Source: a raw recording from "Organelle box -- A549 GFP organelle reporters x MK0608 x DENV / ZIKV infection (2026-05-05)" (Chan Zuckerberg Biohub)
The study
Live A549 human lung adenocarcinoma cells carrying one GFP organelle marker and one mCherry virus reporter are imaged with or without dengue (DENV) or Zika (ZIKV) infection, in MK-0608, an inhibitor of viral genome replication, or its solvent DMSO.

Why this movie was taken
It is one of many fields in a systematic collection, here an uninfected control with 30 µM MK-0608; DMSO fields are in well D2. Top left: GFP-G3BP1, a stress granule marker, as a maximum projection that may not span the cells' whole depth. Top right: label-free phase, one plane. Bottom left: mCherry pAL40, a DENV infection sensor; from general knowledge, such sensors are anchored in the endoplasmic reticulum and move into the nucleus once cut by viral protease. Bottom right: merge, GFP green, mCherry magenta. Spinning-disk confocal, 0.353 µm per pixel, four frames at 0, 6, 12 and 18 h after the first. The time of drug addition is not given. Gamma is 0.7, the brightest parts can saturate, and bleaching, drift and focus are uncorrected. Cells can move, divide or detach unseen between frames. Fields of one well may overlap and are not independent replicates.

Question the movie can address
Without virus but with MK-0608, how are G3BP1 and the sensor distributed, and do they or the cells change over 18 h?

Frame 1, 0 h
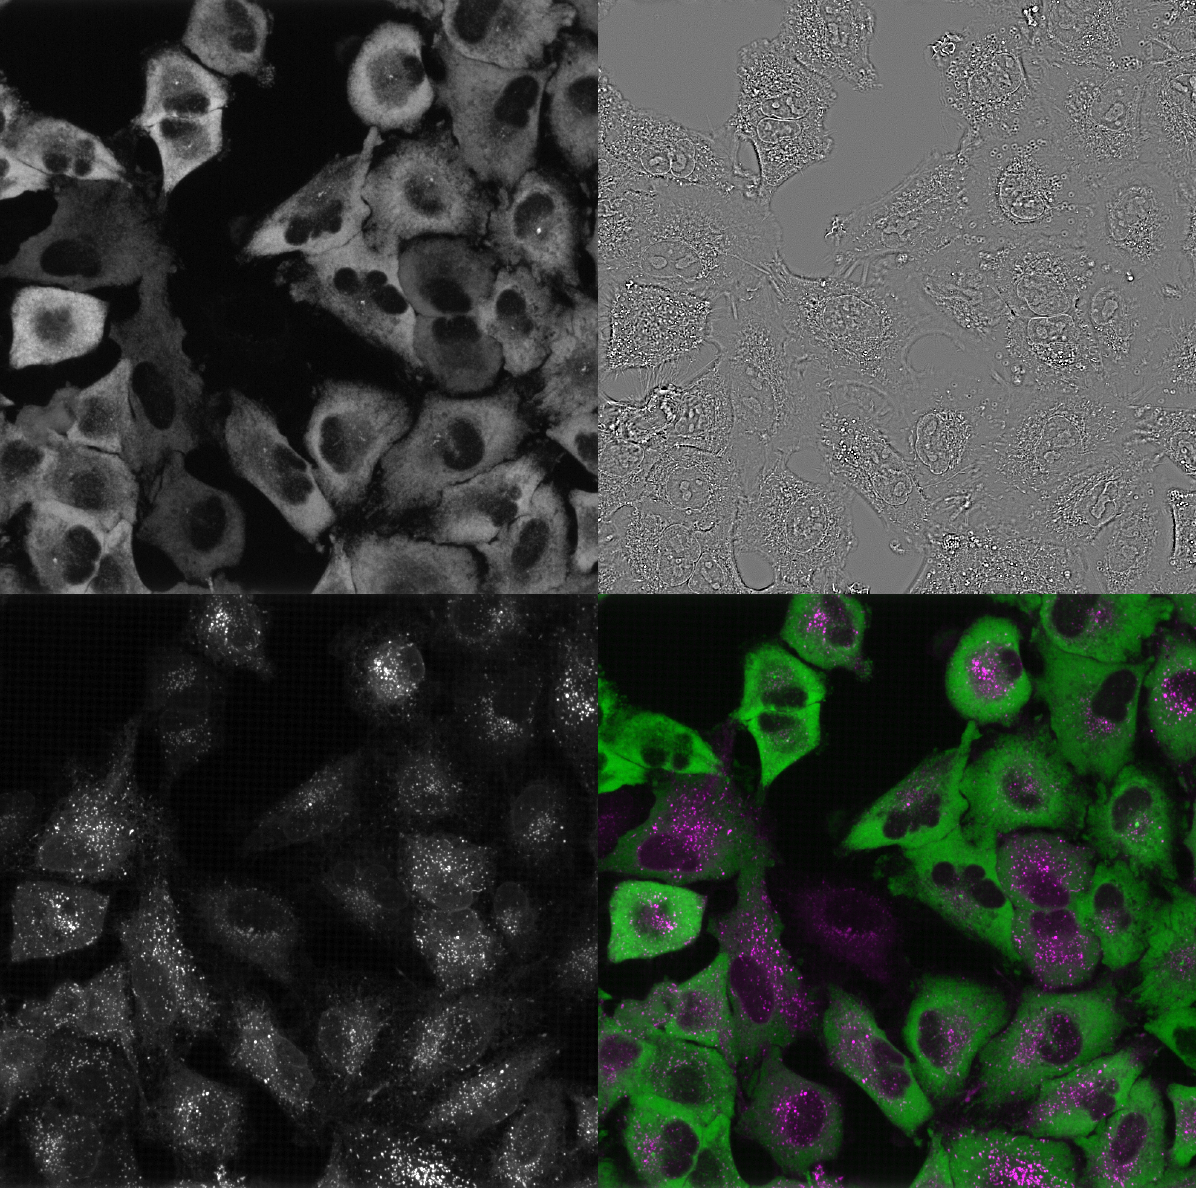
These A549 cells carry two reporters of virus-related events but no virus, so the experiment asks whether MK-0608 alone disturbs them. G3BP1 is an RNA-binding protein that normally stays dispersed in the cytosol; when translation initiation stalls and untranslated mRNA accumulates, it condenses with that RNA into stress granules. MK-0608 is a nucleoside analogue aimed at the viral RNA polymerase, which is absent here, so any response would point to an effect on the host or to culture and imaging.

At this point the cells look largely unstressed. G3BP1 fills the cytoplasm evenly and is excluded from nuclei, with only a few small specks in some cells rather than many granules. Its level differs widely between cells, and two sensor-positive cells have almost none, probably reflecting uneven transgene expression; one of them lies in what G3BP1 alone would show as empty space. The sensor forms cytoplasmic puncta, often clustered beside the nucleus, over a faint haze that outlines some nuclei, consistent with an intact ER-anchored pool. The puncta may be lysosomes holding degradation-resistant mCherry, but no marker tests this. No nucleus is strongly filled, as expected without viral protease. Phase shows spread, adherent cells with clear nucleoli; several have lobed or multiple nuclei, so some divisions were probably abnormal before filming.

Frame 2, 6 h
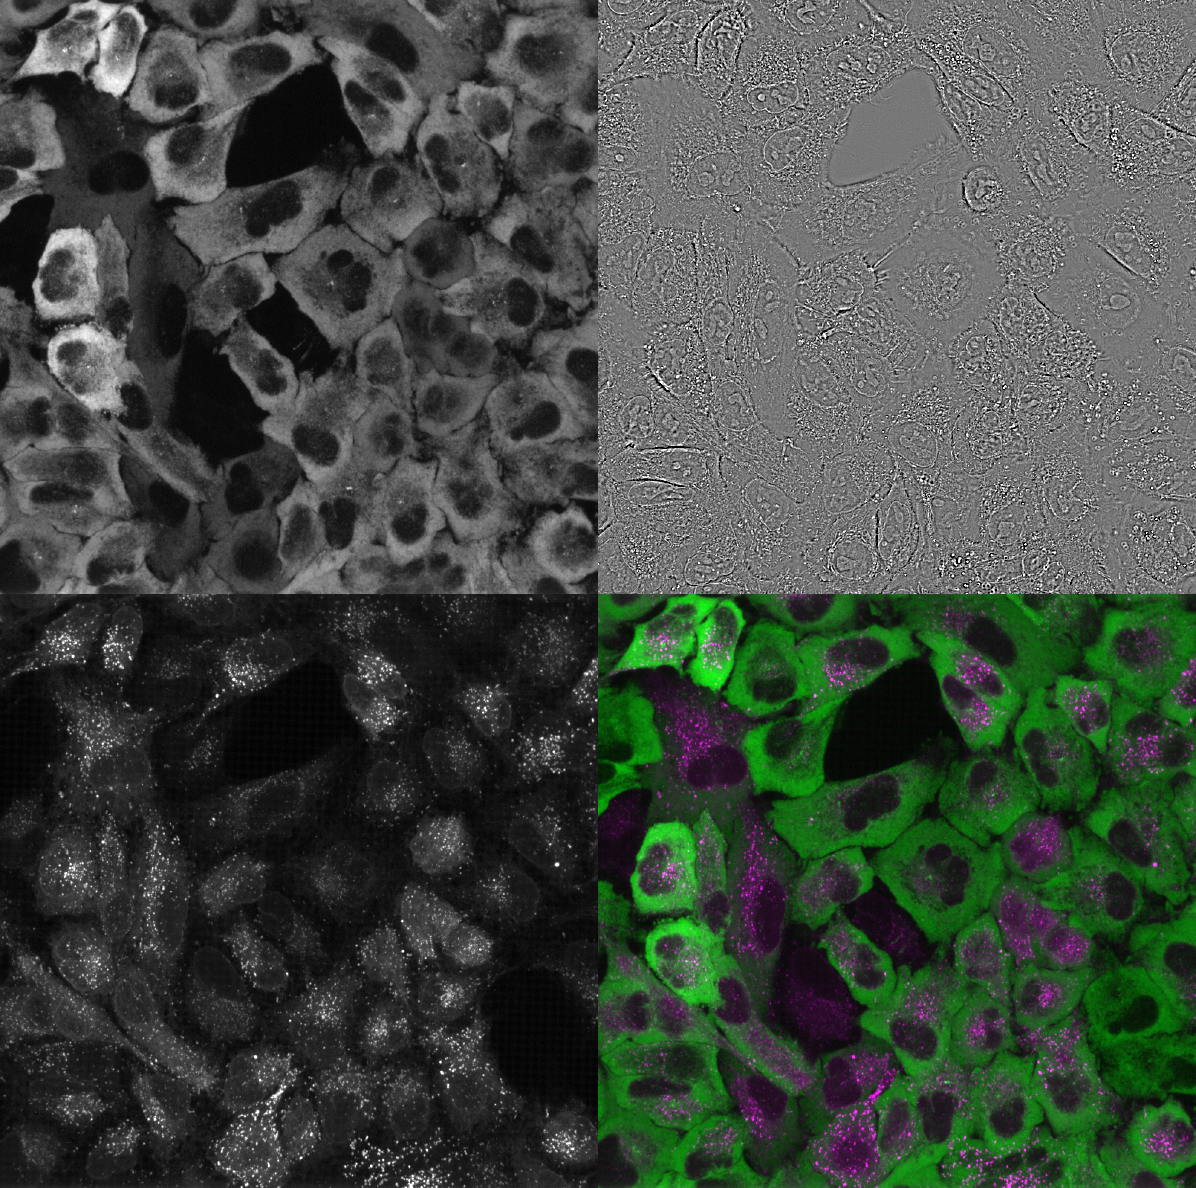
The cells have closed most of the open space into a nearly continuous sheet, with no sign of a stress response. Bare ground falls from about a sixth of the field to about 3%, and nuclei rise from roughly 40 to 60 by eye. Several unusual cells can still be recognised close to where they were, so this is essentially the same field and a stage shift cannot explain the filling. Three of these distinctive groups have about doubled: one very G3BP1-rich cell is now two, the central G3BP1-null cell is now two, and the adjoining low-G3BP1, sensor-rich pair has become a cluster with about four nuclei. They have probably divided, though similar cells could have moved in. Untreated A549 cells double in about 24 h [PMC7781920], so migration into the field probably adds to the gain. The filling doesn't measure growth in MK-0608, but it argues against widespread cell loss here. No cell is clearly caught in mitosis.

G3BP1 remains dispersed in the cytosol with only sparse specks, so translation has probably not stalled broadly, although granules could form and dissolve between frames. The sensor keeps its puncta and haze. In the compact, low-G3BP1 cluster the haze over the nuclei is stronger than before, but G3BP1 signal over those nuclei has risen too, so the cause is more likely cytoplasm above or below them than cleaved sensor. A dark patch in the sensor signal contains cells with G3BP1 but little sensor, so reporter expression is uneven in both directions.

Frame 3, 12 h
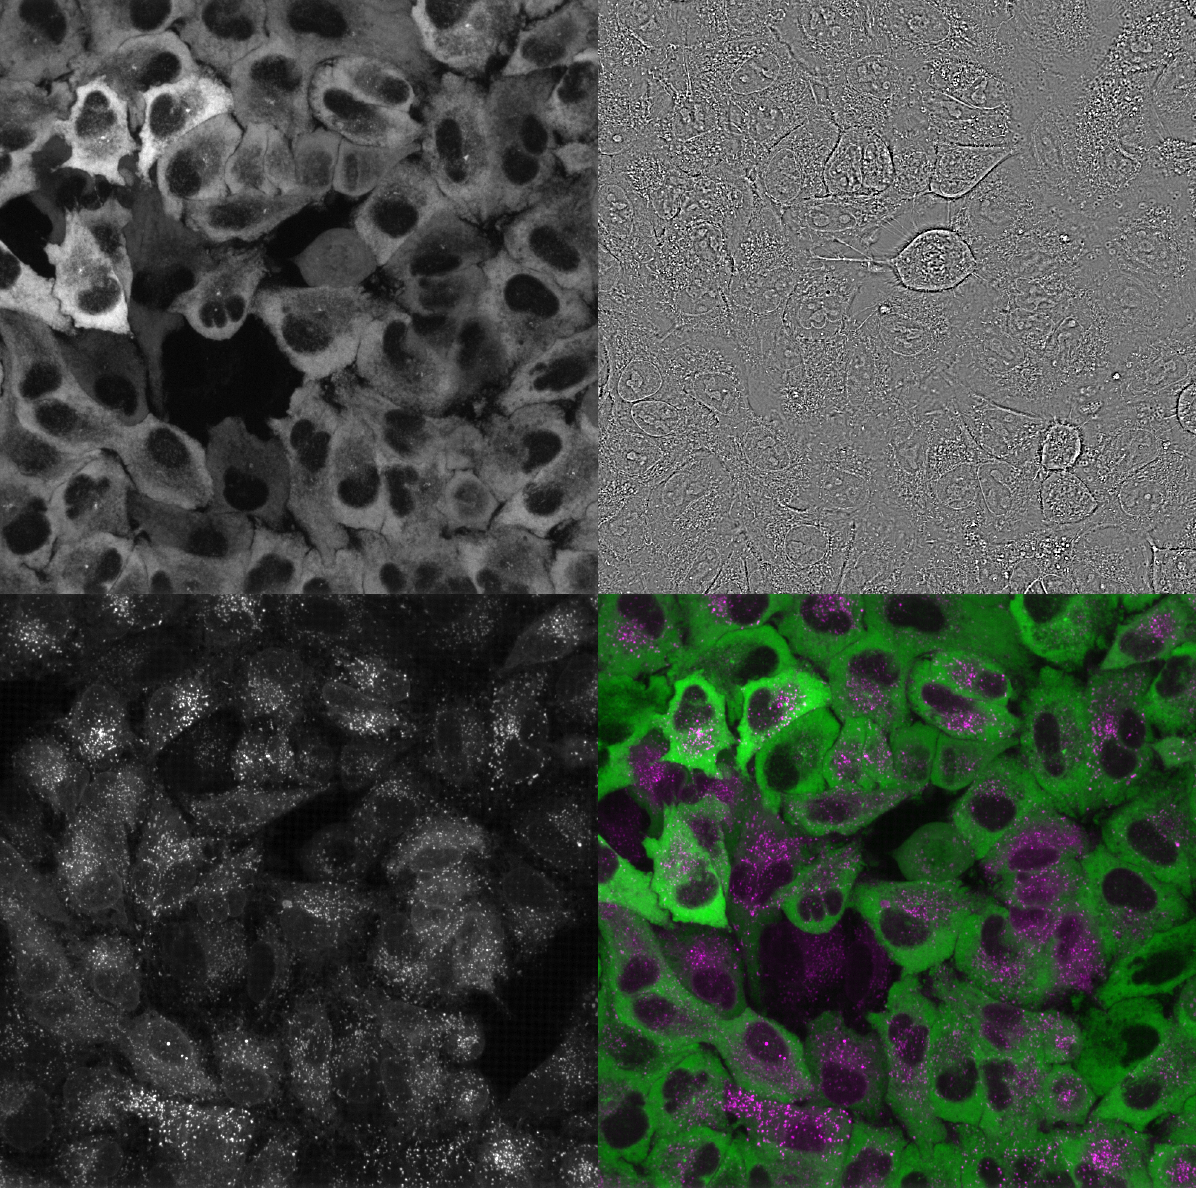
At least one uninfected A549 cell has probably entered mitosis in MK-0608, so the drug does not seem to have stopped the cell cycle across the population. This cell has rounded up, trailing thin retraction fibres, and G3BP1 spreads through it without a clear nuclear shadow, as expected once the nuclear envelope breaks down; early detachment is less likely but possible. It sits where a spread cell with a lobed nucleus lay 6 h earlier and is probably that cell. Nearby, a cell has a straight bar that excludes G3BP1, but it is still spread, lies flat against a similar neighbour, and phase shows no chromosome plate. The bar is therefore more likely a folded or partly covered nucleus, or that of a young daughter, than a metaphase plate. Two other close pairs of small cells, some with thick rounded edges, could be recent daughters, and another rounded cell is cut by the field edge. No division is seen finishing, so this gives no rate.

The large bare gap has closed, so neighbours are still spreading or migrating. The smaller opening around the rounded cell is new, since cells covered that ground 6 h earlier; the rounding cell probably left it by pulling in its edges. The G3BP1-dark area below it is not bare: it holds weakly sensor-positive cells. G3BP1 otherwise remains dispersed with sparse specks, and interphase nuclei show no strong sensor filling. The sensor-poor patch persists in about the same place, arguing for lasting differences in reporter expression.

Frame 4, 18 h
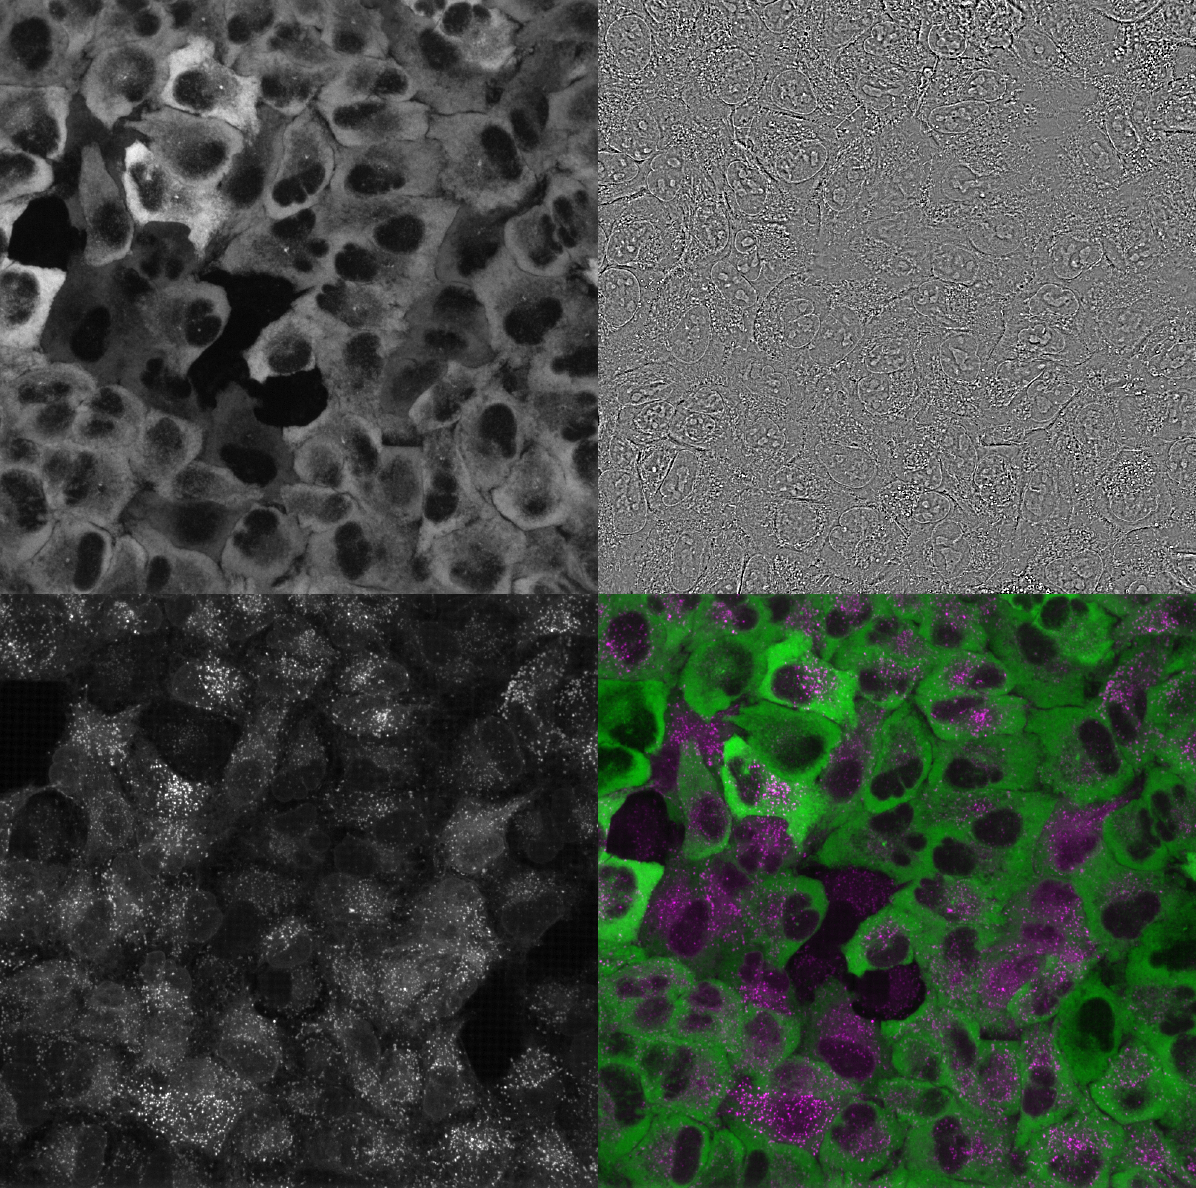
The cells have covered the opening around the rounded cell, and this uninfected monolayer still shows no clear stress or sensor-cleavage response after 18 h of imaging in MK-0608. The rounded cell with retraction fibres is gone and spread cells occupy its place. It may have divided and respread, or detached; six-hour sampling can't tell. No cell is plainly rounded now.

The G3BP1-dark area has become smaller patches with a G3BP1-positive cell between them. Faint sensor signal shows the patches are still occupied by low-expressing cells, so neighbours probably moved between or over them, though division isn't excluded.

G3BP1 stays cytosolic with sparse specks, and its level is little changed since the start. The sensor keeps its puncta and haze without strong nuclear filling, but the haze over G3BP1-positive cells has climbed to about 1.5 times its 0 h level. It rises less in the other uninfected fields checked, including DMSO, so sensor build-up or thicker, crowded cells are likelier than viral-type cleavage; a drug contribution is untested. Sensor-poor cells persist. Nucleoli remain distinct, and lobed or multiple nuclei are common. They were present at the start and also occur in DMSO fields, so they need no drug effect, though their frequency was not compared.

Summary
These uninfected A549 cells lack the viral polymerase that MK-0608 targets and the viral protease that cuts the sensor, so neither reporter should respond unless the drug, culture or imaging disturbs the host. G3BP1, which condenses with stalled mRNA during stress, stays dispersed in the cytosol from 0 to 18 h, with sparse specks in some cells. The sensor remains in cytoplasmic puncta and a faint haze, consistent with an uncut ER-anchored pool, and no nucleus fills strongly. The haze does rise, to about 1.5 times its starting level by 18 h, while G3BP1 hardly changes. The population itself changes. Cells are spread with open spaces at 0 h and form a nearly continuous sheet at 6 h, when three recognisable groups have about doubled, probably by division; migration likely adds to the filling. At 12 h one cell has rounded up on retraction fibres without a nuclear shadow, probably in mitosis, and leaves a new opening that is covered by 18 h. Its outcome was not seen.

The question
The movie answers this partly. The distributions are clear in all four frames: G3BP1 is cytosolic and largely excluded from interphase nuclei, and the sensor is cytoplasmic and punctate. Neither shows a clear redistribution over 18 h, though transient granules between frames could be missed. A weak nuclear sensor pool can't be excluded in a cluster of low-G3BP1, sensor-rich cells, where haze overlies the nuclei, most strongly at 6 h when the cells are compact. The cells become crowded (0 to 6 h) and at least one probably enters mitosis (12 h), so broad toxicity or complete arrest is unlikely. Three DMSO fields likewise fill in, keep G3BP1 dispersed with sparse specks and keep the sensor punctate; their haze rises only about 1.1 to 1.25 times. They come from one other well and start at different densities, so subtler drug effects on growth, nuclei or expression need counts across replicate wells and the time of drug addition.

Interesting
1. Lobed or multiple nuclei are common at 0 and 18 h and also occur in DMSO fields. Failed cytokinesis or chromosome missegregation could produce them, and A549 cells are aneuploid. I am confident of the shapes but not of the cause. Frequent imaging with a histone marker and membrane dye, in drug and DMSO, would test this.

2. Reporter levels vary independently: some cells have sensor but little or no G3BP1 from 0 h on, and a sensor-poor patch containing G3BP1-positive cells persists from 6 to 18 h. Related cells may share transgene silencing or lack a reporter; the apparent doubling of like-expressing groups between 0 and 6 h fits this. The variation is clear, but shared ancestry is a guess. Lineage tracking, or sorting and regrowing low-expressing cells, would test it, and would show whether G3BP1 or sensor readouts miss infected cells.

3. Sensor puncta often cluster beside the nucleus without infection, in drug and in DMSO. They could be lysosomes holding mCherry that survived ER turnover, since red fluorescent tags cut from a fusion can persist there [PMC10085801], or sensor aggregates. I am confident that they aren't a viral response, and less sure of their identity. LAMP1 staining, lysosomal dye and autophagy inhibition would distinguish these possibilities.

